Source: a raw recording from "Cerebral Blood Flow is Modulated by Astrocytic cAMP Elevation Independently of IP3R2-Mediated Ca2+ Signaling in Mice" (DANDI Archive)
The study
Astrocytes wrap the brain's blood vessels. The authors ask whether raising astrocyte cAMP changes vessel diameter, and whether this needs calcium release through the IP3 receptor type 2 (IP3R2). bPAC, a bacterial enzyme that makes cAMP under blue light, is expressed in mouse cortical astrocytes by AAV.

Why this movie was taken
It is one of many recordings comparing IP3R2 knockouts with control mice and other stimuli; it was not chosen for what it shows. Awake male IP3R2 knockout with bPAC, 14 weeks; somatosensory cortex from above, one-photon macroscope. Left: fluorescence of a red astrocyte calcium indicator, brighter when calcium rises; vessels are dark and single cells are not resolved. Right: smoothed brightness change from the first 14 s (mid-grey none, white brighter, black dimmer; -20% to +20%). Blood volume, movement and bleaching also change brightness; motion and bleaching are uncorrected. Blue light is on from 14.2 to 15.2 s; the even flash then is light leaking into the camera. Excerpt of a longer recording, 0 to 89.4 s, 150 frames, each averaging 3 raw frames (about 0.6 s per frame). Spatial scale not recorded; the view may be rotated or mirrored.

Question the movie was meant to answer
Without IP3R2, does astrocyte calcium fluorescence or the appearance of the vessels change after the blue-light pulse, and if so when and where?

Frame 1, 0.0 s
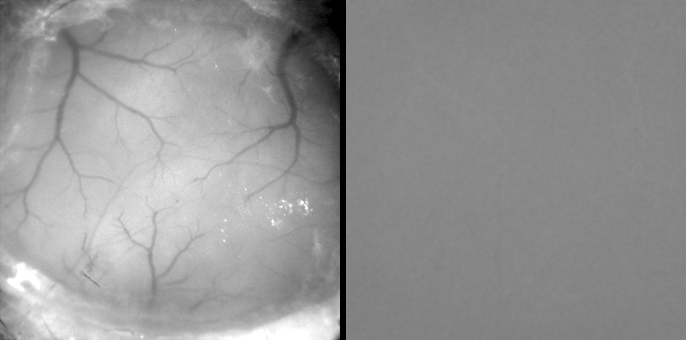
Astrocytes tile this somatosensory cortex and press their endfeet against its vessels, so they sit between neurons and the smooth muscle and pericytes that set vessel diameter. Their pooled calcium indicator gives the diffuse glow across the window, while haemoglobin absorbs light and leaves the pial vessels as dark branching trees. The thickest, darkest trees are probably veins draining toward the window's edges, and some fainter, thinner vessels crossing between them may be arterioles, though the contrast alone cannot settle this. The scattered bright specks are possibly indicator aggregates or autofluorescent debris.

In wild-type astrocytes, noradrenaline and other transmitters acting through Gq receptors make IP3, which opens IP3R2 on the endoplasmic reticulum and releases calcium. That main release route is missing here. Blue light will instead drive bPAC to make cAMP inside the astrocytes, testing whether cAMP can still alter calcium or vessel tone through other routes, such as PKA, Epac or calcium entry.

For now the cortex is unstimulated: the change map is almost uniformly mid-grey, with only very faint vessel-like traces, so astrocyte calcium and blood volume lie close to their average for the first 14 s. No local calcium surge or vessel response stands out.

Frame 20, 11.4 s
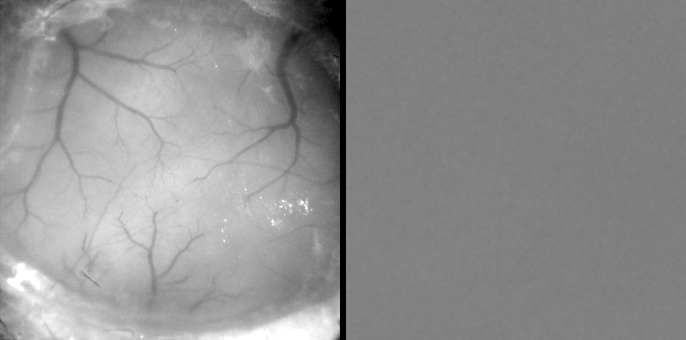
The resting cortex holds steady through this pre-stimulus stretch. Astrocyte calcium shows no local surge or spreading wave, and the vessel trees keep their calibre and branching. The large, probably venous trunks do swing faintly, darker against the tissue around 2 to 3 s and 9 to 9.6 s and paler around 6.6 to 7.2 s, by several percent of their contrast.

The swings are shared by separate trees, and the cortex hardly moves while they happen, so they probably reflect small changes in how much haemoglobin, or how well oxygenated a blood, fills the vessels, as arousal and spontaneous vasomotion produce in awake mice. The whole window brightens by about 1.5% as the vessels pale near 7 s and dims slightly as they darken, which suits the same cause and is too even to assign to astrocyte calcium.

bPAC has not yet been driven by the blue pulse, so this is the resting variability of a cortex lacking IP3R2. A response to cAMP would have to be larger or longer-lasting than these brief vessel swings.

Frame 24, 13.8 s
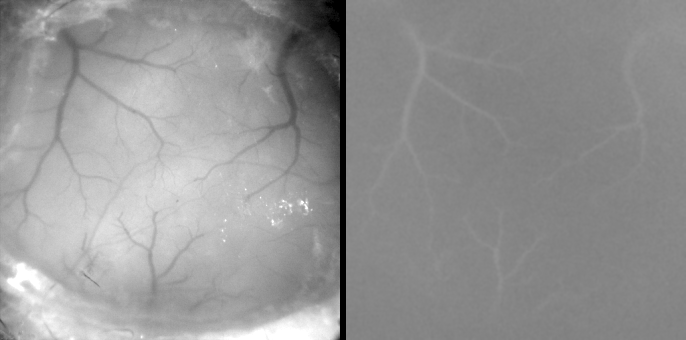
The cortex makes its clearest spontaneous vascular swing so far, just before the scheduled blue pulse. The vessel trees are very faintly dark at 12.0 s, near neutral at 12.6 s, then paler than average at 13.2 s and more so at 13.8 s, when the large trees have lost roughly 10 to 16% of their contrast. All of them change together, from trunks into branches, which suggests a shared cause rather than one vessel's response.

The trunks pale without becoming clearly narrower, so they are probably absorbing less because they hold less haemoglobin or better-oxygenated blood, not because they constrict. Defocus would blur and widen them, and they stay as narrow as before. Arousal or body movement is a plausible trigger, and the cortex does make a barely detectable movement at 12.6 to 13.2 s. No local astrocyte calcium surge accompanies the swing, and the weak overall lift at 13.8 s is too even to assign to calcium.

Because the paling begins before the pulse, bPAC cannot explain its onset, and later vessel changes must be judged against this larger resting swing.

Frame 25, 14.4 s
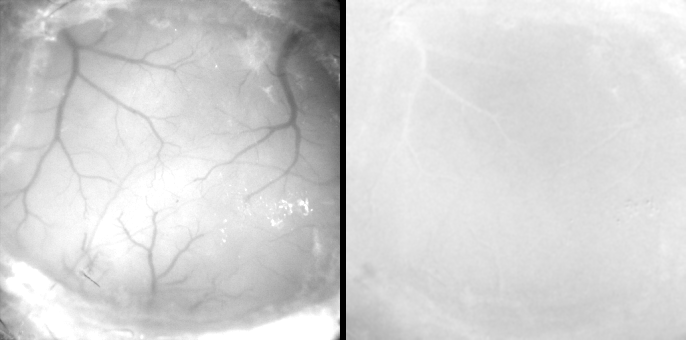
Blue light has now reached the cortex, so bPAC's flavin-binding domain should be switching on and astrocytes should be starting to turn ATP into cAMP. Nothing here reports cAMP itself. The roughly 15% brightening fills the tissue, vessels and window rim within one frame, which fits stray blue light rather than astrocyte calcium; a small calcium change underneath would be hidden.

The vessels keep their visible calibre and branching. The upper-left tree still looks paler than the tissue around it, while the opposite tree is faint and the lower one has almost vanished from the map. In another recording of this mouse, without a preceding swing, the same light leak left the vessels darker than the tissue. Any paling seen here therefore survives in spite of the leak, and the vascular swing that began before the pulse is probably still under way. It is not evidence of constriction.

In neurons, cAMP made by bPAC after a 50 ms flash opens cAMP-gated channels within about a second, and the current takes about 10 s to halve (PMC8522238). Any effect through PKA, Epac or calcium entry could therefore outlast this pulse and should be judged after the flash ends.

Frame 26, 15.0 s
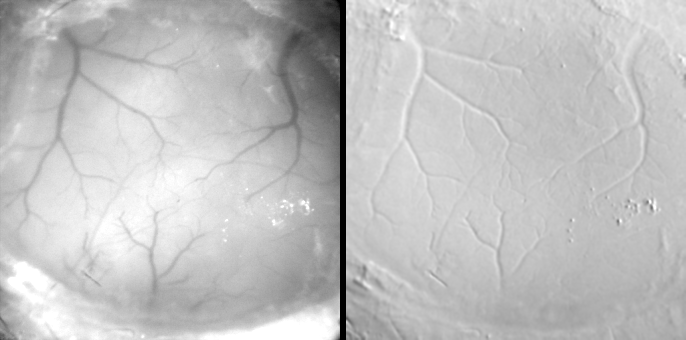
The awake mouse appears to have moved during the pulse, shifting its cortex slightly under the window, by about a fifth of a large trunk's width. Vessels all over the field now have a pale edge on one side and a dark edge on the other. The bright specks pair in the opposite order, as expected if dark vessels and bright specks all moved the same way. The mouse may have reacted to the flash, or this may be a chance movement; the same pulse did not move the cortex in another recording of this animal. The vessels' pale relief is therefore not evidence of constriction, though the earlier vascular swing could lie beneath it.

The brightening has fallen by about a quarter, to 11%, as the pulse ends, as expected for blue light leak. It is no longer quite even: the left and lower-central tissue holds a few percent more than the right, although the leak began almost uniform. A small diffuse rise in the astrocyte indicator may already be starting there, but no discrete patch or wave appears. In wild-type mice, movement and arousal release noradrenaline, which raises astrocyte calcium largely through IP3R2 a few seconds later. That route is missing here, so a calcium rise would need another explanation. bPAC is probably making cAMP by now, but no response can be separated from the movement.

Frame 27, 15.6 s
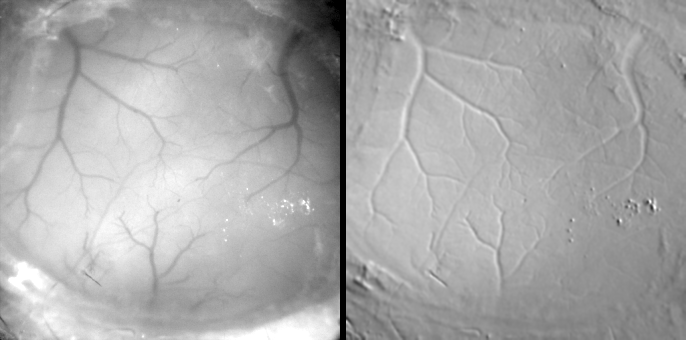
The blue light is off, and the cortex has moved a little further beneath its window, now by about a quarter of a large trunk's width. Vessels keep a pale edge on one side and a dark edge on the other, more distinct than before, and the bright specks still pair in the opposite order. The mouse has therefore not settled back to its earlier position. Allowing for the shift, the large trunks remain modestly paler than at rest without being narrower, so less blood or better-oxygenated blood may contribute, but nothing indicates constriction.

The tissue's brightening has fallen again yet remains well above baseline, by about 9 to 10% in left and lower-central tissue and only about 2 to 4% toward the right. That is more than the resting swings produced. It could be a diffuse astrocyte calcium rise or a lingering blue-light effect on the indicator; photoactivation of R-GECO1, one red indicator, halves within a second (PMC3586699). Falling blood volume could add to it. No discrete calcium patch or wave appears. bPAC-made cAMP is probably present, but its effect cannot yet be separated from these alternatives.

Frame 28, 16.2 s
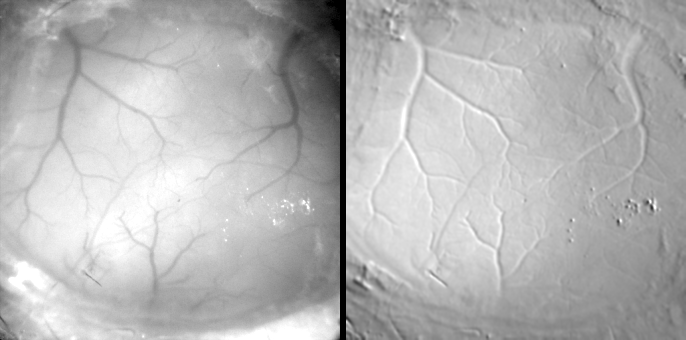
The cortex is brightening again about 1 s after the blue light went off, reversing the fall that followed the flash. Left and lower-central tissue gains about 4 to 5%, reaching roughly 14% above the pre-pulse average, while the far right gains about 1%. It is diffuse, with no spreading front. Stray blue light cannot explain a rise that starts in the dark, and a decaying light effect on the indicator alone would not fit well either.

A broad astrocyte calcium rise is possible, and without IP3R2 it would need another route, such as calcium entry. The large vessels brighten together with the tissue, so their contrast against it barely changes. In the resting swings a much larger loss of vessel contrast came with only a percent or two of brightening, so falling blood volume alone is an unlikely cause, though it could contribute. The cortex remains displaced with only slight further movement, too little to lift broad areas of tissue.

The faint oblique vessel stays visible as a darker line. It may be an arteriole, but no diameter change is clear.

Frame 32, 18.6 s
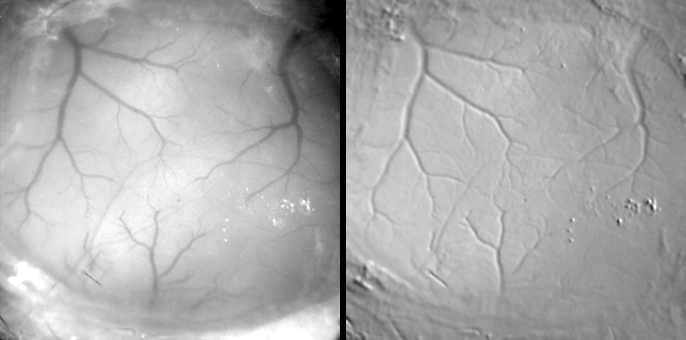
The cortex's diffuse brightening proves brief: it peaks at about 16.8 to 17.4 s, roughly 2 s after the blue light ended, then fades through 18.6 s. Left and lower-central tissue reaches about 15% above the pre-pulse average and still holds about 10%, while the far right reaches only about 3%. All regions peak together, so no front of astrocyte calcium travels across the tissue.

The large vessels do not follow the tissue. They go from slightly pale to clearly dark against it while it is bright, and by 18.6 s most have roughly 10 to 15% more contrast than at rest. Specks and edges show almost no further movement. Blood, or less oxygenated blood, is therefore probably returning to the trunks and may help to end the brightening, but the peak itself came as the trunks were darkening, which favours a change in the astrocyte indicator over emptying vessels. Other recordings with the same pulse, including another of this mouse and one from a wild-type bPAC mouse, show a smaller rise peaking at 16.2 to 17.4 s, so it is probably tied to the light pulse and does not need IP3R2.

Nothing here separates bPAC-made cAMP from a direct light effect on cells or indicator. The faint oblique vessel, possibly an arteriole, also gains contrast without a clear diameter change.

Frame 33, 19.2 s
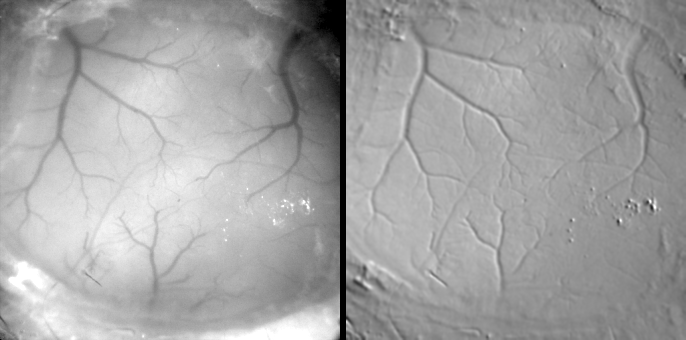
The cortex keeps losing its brief diffuse brightening, now about 4 s after the blue light ended. Left and lower-central tissue dims by about 3% more, to some 7% above the pre-pulse average, while the right stands at about 1 to 3%. The tissue fades together, without a receding patch or front, so this looks like the tail of one widespread swing rather than astrocytes signalling in sequence.

The large vessels reach or hold their darkest state so far, with about 10 to 15% more contrast than at rest, a little beyond the resting swings. Their trunks are not clearly wider, so they probably carry more haemoglobin, or less oxygenated blood, rather than having dilated visibly. The same vessels also darken at this moment in another recording of this mouse, which suggests a vascular response that follows the pulse. A subsiding astrocyte indicator signal probably accounts for part of the tissue's fall. The paired edges and specks persist, so the cortex remains displaced but is nearly still.

The oblique vessel, possibly an arteriole, stays faintly visible without clear widening or narrowing. bPAC-made cAMP is probably still present, but the pulse's light could act on vessels by itself.

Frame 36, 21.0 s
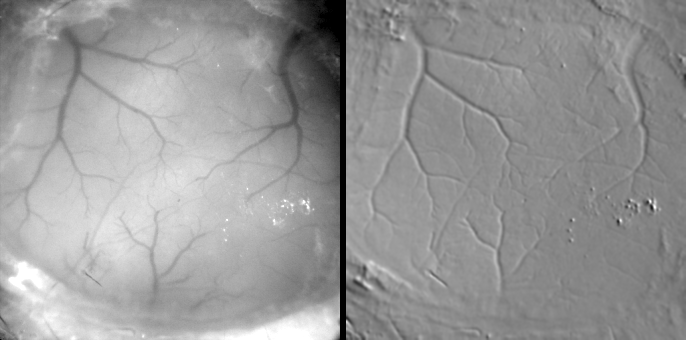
The cortex continues to lose its brief brightening, and by 21.0 s, about 6 s after the blue light ended, most of its tissue is within 2 to 3% of the pre-pulse average, with the left margin still 4 to 5% above it. The dimming is stepwise and in one direction. It is strongest in tissue within and around the upper-left vessel tree, so most of the earlier excess on the left has gone. No front moves through the tissue, and nothing yet resembles a sustained astrocyte calcium rise.

The large, probably venous trunks lose most of the extra darkness they had near 19 s while the tissue between them still dims. Refilling of the trunks therefore does not explain this step. Subsiding astrocyte calcium or a fading light effect on the indicator would dim tissue this way, and blood entering small arterioles and capillaries below the resolved vessels could add to it.

The unchanged edges and specks show the cortex is still displaced but nearly motionless. The oblique vessel, possibly an arteriole, shows no clear diameter change, so a cAMP effect on tone remains undemonstrated.

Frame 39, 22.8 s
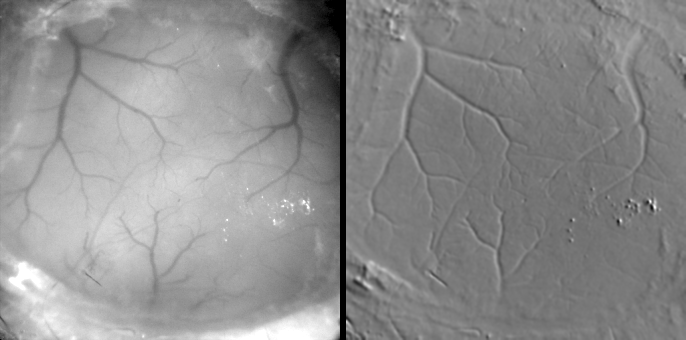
The cortex goes on losing fluorescence in even steps, and by 22.8 s, nearly 8 s after the blue light ended, its central tissue has passed the pre-pulse average and lies 1 to 2% below it. Tissue in and between the left and lower vessel trees dims most, by 3 to 4%, while the left margin stays just above average. It dims together, with no front, so no calcium wave is apparent.

Bleaching would hardly remove this much in under 2 s when the resting cortex showed no such loss. More haemoglobin in small, unresolved vessels, as they dilate, or falling astrocyte calcium could explain it. The large, probably venous trunks are back near their resting contrast, or slightly paler, and specks and edges stay put, so new movement is unlikely.

The oblique vessel, possibly an arteriole, does not visibly widen. Timing alone would allow a slow cAMP effect on tone, but a late response to arousal, or to the light itself, fits equally well. A clear, lasting drop below baseline would be more informative.

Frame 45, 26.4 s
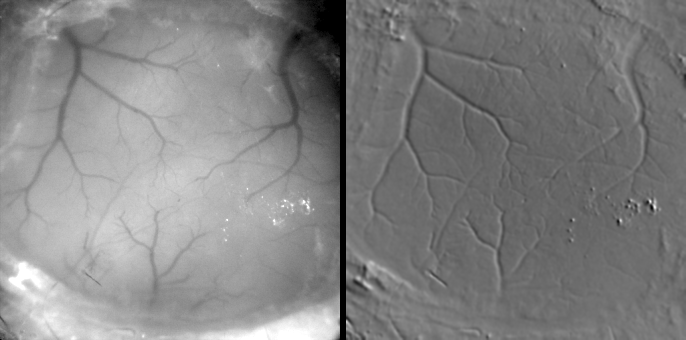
The cortex's tissue now dips below its pre-pulse average, about 11 s after the blue light ended, but not in a steady slide. The fall pauses with a slight recovery near 24.0 to 24.6 s, then resumes through 26.4 s, reaching perhaps a few percent below baseline. Tissue between the branches of the upper-left tree and toward the centre darkens most, without a moving front, while the left margin stays lighter.

The large, probably venous trunks gain stronger dark edges as the tissue dims, while the specks barely change. This fits more blood in trunks and small unresolved vessels together, though slight movement or refocusing could sharpen those edges. Lower astrocyte calcium would dim the tissue but would not by itself single out vessel edges.

A delayed dilation driven by bPAC-made cAMP is possible. The brief reversal fits slow spontaneous vasomotion equally well, and the oblique vessel, possibly an arteriole, does not clearly widen, so the dip must persist to count as a response.

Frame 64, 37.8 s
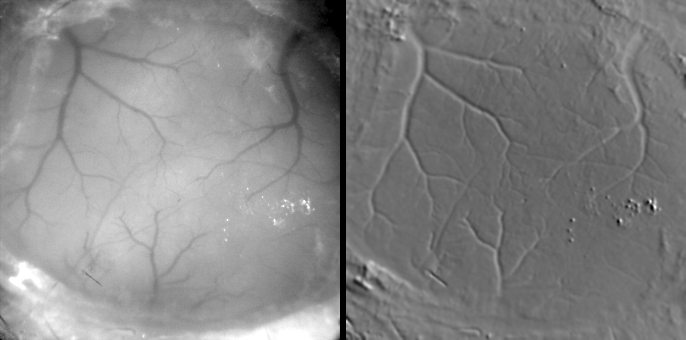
The cortex holds its shallow loss of fluorescence rather than rebounding promptly. Its tissue darkens a little further, to about 5 to 6% below the pre-pulse average at 32.4 to 33.0 s and again at 35.4 s, 17 to 20 s after the blue light ended, then recovers partly by 37.8 s to about 3 to 4% below. The fall is deeper between the branches of the upper-left tree than at the left margin, with no moving front.

The cortex makes a second, small sideways movement near 29.4 s and does not return, so the mouse probably moved again. Allowing for this, the large, probably venous trunks still take part: they are paler at 29 to 31 s, return to about their resting contrast at the troughs, and pale again as the tissue lightens. Tissue and trunks changing together favours rising and falling blood content over calcium alone. Bleaching may add to the offset but cannot produce the recovery.

The dip has now outlasted the earlier brief swings, so dilation of small vessels becomes more plausible. bPAC-made cAMP is one possible cause, but blue light alone can relax arteriolar muscle and dilate cortical vessels in mice without any light-sensitive protein (PMC5290324), and arousal could also act. The upper-left trunk is at most about 5% broader than at rest, which slight defocus could mimic, and the oblique vessel shows no clear widening. Lower astrocyte calcium could also contribute.

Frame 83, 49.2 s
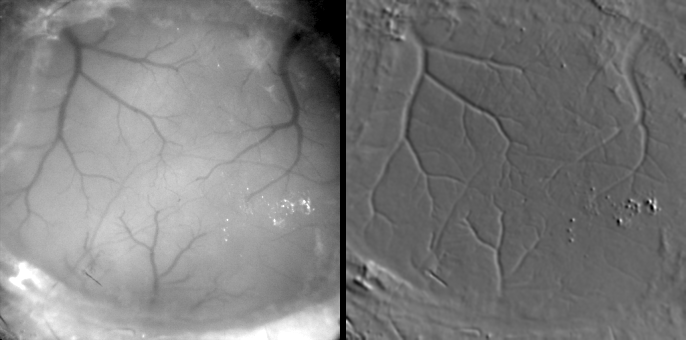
The cortex keeps fluctuating on top of a lasting loss of fluorescence. Its tissue lightens to about 3% below the pre-pulse average near 38.4 to 39.0 s, dips near 40.2 s and again near 42.6 s, and returns to about 3% below at 43.8 and 45.6 s. It then darkens within about 1 s and stays dark, reaching its lowest so far, about 6% below average, at 48.6 s, 33 s after the blue light ended. The falls are broad, with no calcium wave.

The large, probably venous trunks darken against the tissue in the dips and pale between them, while the cortex stays almost still. This favours more blood in trunks and small vessels together, repeatedly and reversibly. The spacing of the dips is irregular, from about 2 to 6 s, which suits vasomotion or repeated arousal better than one smooth cAMP-driven dilation.

The persistent offset could still include dilation of small vessels, whether driven by cAMP or by the light itself, lower astrocyte calcium, or bleaching. The oblique vessel, possibly an arteriole, shows no lasting diameter change.

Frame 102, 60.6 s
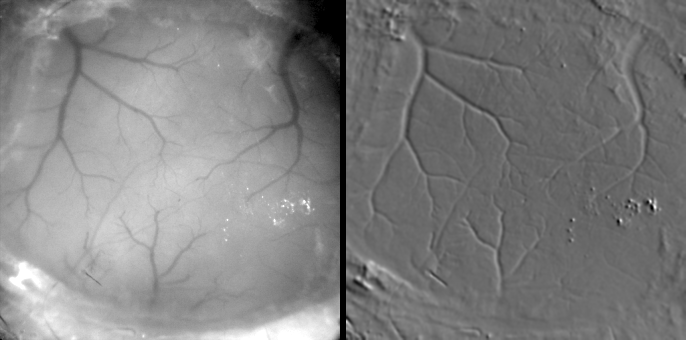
The cortex keeps fluctuating around a lowered level instead of settling. Its tissue stays 5 to 6% below the pre-pulse average through about 52.8 s, lightens to about 3% below at 55.2 to 55.8 s, darkens again to a low near 59.4 s, and has partly recovered by 60.6 s, some 45 s after the blue light ended. The change is broad, with no patch or front of astrocyte calcium.

The large, probably venous trunks again gain contrast in the dark phases and pale in between, while the specks stay put. This still favours blood content rising and falling in trunks and small vessels. The swing takes about 7 s from low to low, slower than some of the earlier dips, so irregular vasomotion or arousal fits better than a fixed rhythm.

bPAC-made cAMP should be largely gone by now if it behaves as in neurons, where its effect on cAMP-gated channels halves in about 10 s (PMC8522238), yet the offset shows no clear decay. Bleaching may therefore contribute, and the oblique vessel, possibly an arteriole, shows no lasting change in width.

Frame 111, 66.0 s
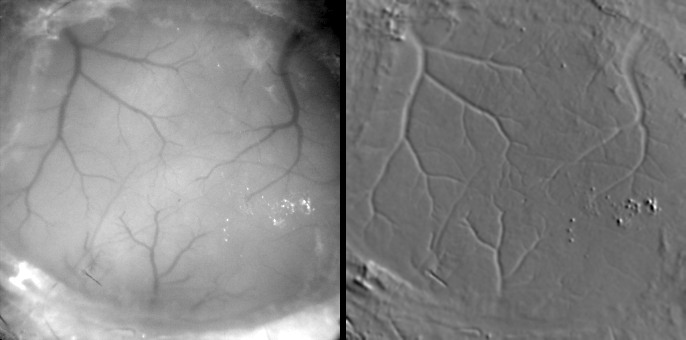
The cortex runs through one more brief dip and recovery, so it still shows no settled response about 51 s after the blue light ended. Its tissue darkens from 61.2 s, is lowest around 61.8 to 63.6 s at about 6% below the pre-pulse average, then lightens quickly by 64.8 s and stays near that level at 66.0 s, slightly brighter than at 60.6 s. The fall is broad, with no travelling front of astrocyte calcium.

The large, probably venous trunks gain contrast at the low point and pale as the tissue lightens, while the specks keep their pairing. Blood content rising and falling within seconds, through vasomotion or arousal, remains the likeliest cause.

This swing begins only about 2 to 3 s after the last low, too fast and reversible for slowly decaying cAMP to explain by itself. The tissue is left about 3% below average, an offset bleaching could share, and the oblique vessel, possibly an arteriole, shows no clear diameter change.

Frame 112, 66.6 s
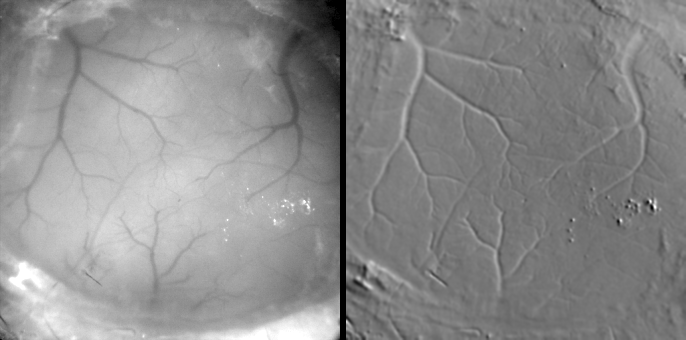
The cortex regains most of its remaining lost fluorescence in one quick step, about 51 s after the blue light ended. Its tissue lightens by roughly 2% within 0.6 s, bringing it close to the pre-pulse average. The rise is broad, including the tissue between the branches of the upper-left tree, with no patch or front to suggest an astrocyte calcium wave.

The large, probably venous trunks lose some of their dark edging and look slightly paler as the tissue lightens, while the specks keep their pairing. Less blood in trunks and small vessels together would explain this, continuing the irregular vasomotion or arousal-linked swings; a small focus shift could also soften the edges.

Because bleaching does not reverse, this near-return limits it to a smaller share of the offset than earlier notes allowed. It also weakens the case for a lasting cAMP-driven dilation, although decaying cAMP could contribute to a slower recovery beneath these swings. The oblique vessel, possibly an arteriole, shows no clear diameter change.

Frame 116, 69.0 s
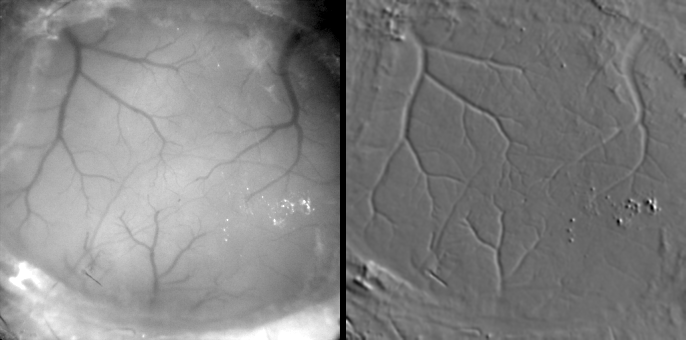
The cortex gives back its recovery almost at once: its tissue stays near, or a touch above, the level of 66.6 s at 67.2 s, then loses fluorescence through 67.8 and 68.4 s and is a few percent below the pre-pulse average by 69.0 s, about 54 s after the blue light ended. The fall is broad, clearest between the branches of the upper-left tree and weaker at the left margin, with no front to suggest an astrocyte calcium wave.

The large, probably venous trunks regain deep dark edges as the tissue dims, while the specks keep their pairing. This repeats the earlier troughs, so blood is probably refilling trunks and small vessels together, through vasomotion or arousal; a focus shift could still add to the edges.

A new fall this late and this fast is hard to attribute to declining cAMP. The near-return at 66.6 s was therefore the crest of a swing, not a settled recovery, and says less about a slow cAMP effect than I suggested. The oblique vessel, possibly an arteriole, shows no clear diameter change.

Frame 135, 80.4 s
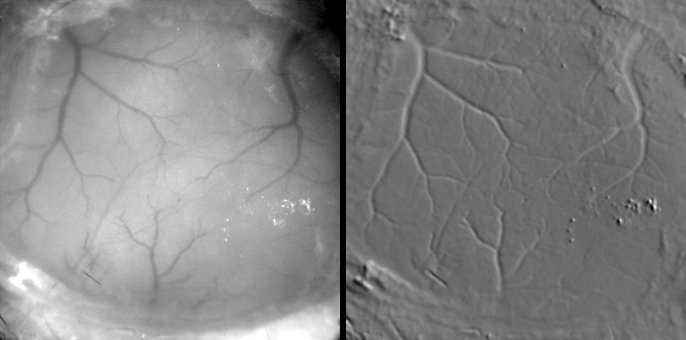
The cortex passes through a longer loss and recovery of fluorescence, ending about 65 s after the blue light went off. Its tissue dims to about 5% below the pre-pulse average by 70.2 s and stays within a percent or so of that level until about 78 s, then lightens quickly to a crest near 79.8 s. At 80.4 s it is already slightly past the crest, though still a little brighter than at 69.0 s. The fall is broad, with no moving front to suggest an astrocyte calcium wave.

The large, probably venous trunks hold near their resting contrast early in the trough, waver, and pale strongly as the tissue recovers, while the specks keep their pairing. Blood probably filled trunks and small vessels and then partly drained, or better-oxygenated blood entered the veins.

This trough lasts longer than the one near 63 s, which fits irregular vasomotion or arousal. A deep dip returning this late argues against one decaying cAMP response, and its reversal against bleaching as the main cause. The oblique vessel, possibly an arteriole, shows no clear lasting diameter change.

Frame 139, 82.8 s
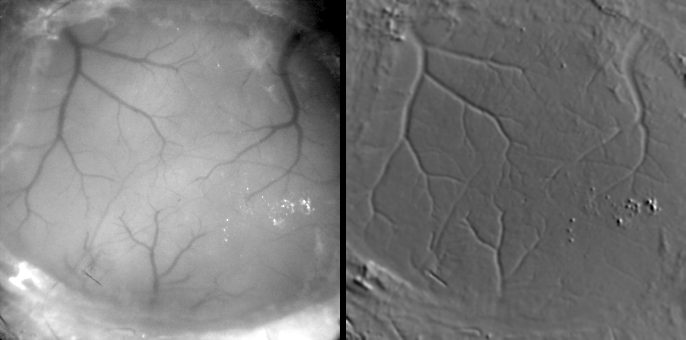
The cortex loses fluorescence again straight after its short crest, about 68 s after the blue light went off. Its tissue dims in small, same-direction steps from 80.4 s through 82.8 s, from about 3% to about 6% below the pre-pulse average, as low as in the deepest earlier troughs. The fall is broad, with the left margin staying slightly lighter. No front suggests an astrocyte calcium wave.

The large, probably venous trunks gain contrast and lose their paleness as the tissue dims, while the specks keep their pairing. Blood is therefore probably refilling trunks and small vessels together, as in earlier troughs; falling astrocyte calcium could add to it.

This renewed fall makes the recovery at 80.4 s another passing crest, fitting irregular vasomotion or arousal better than a response locked to the pulse. The oblique vessel, possibly an arteriole, shows no clear diameter change.

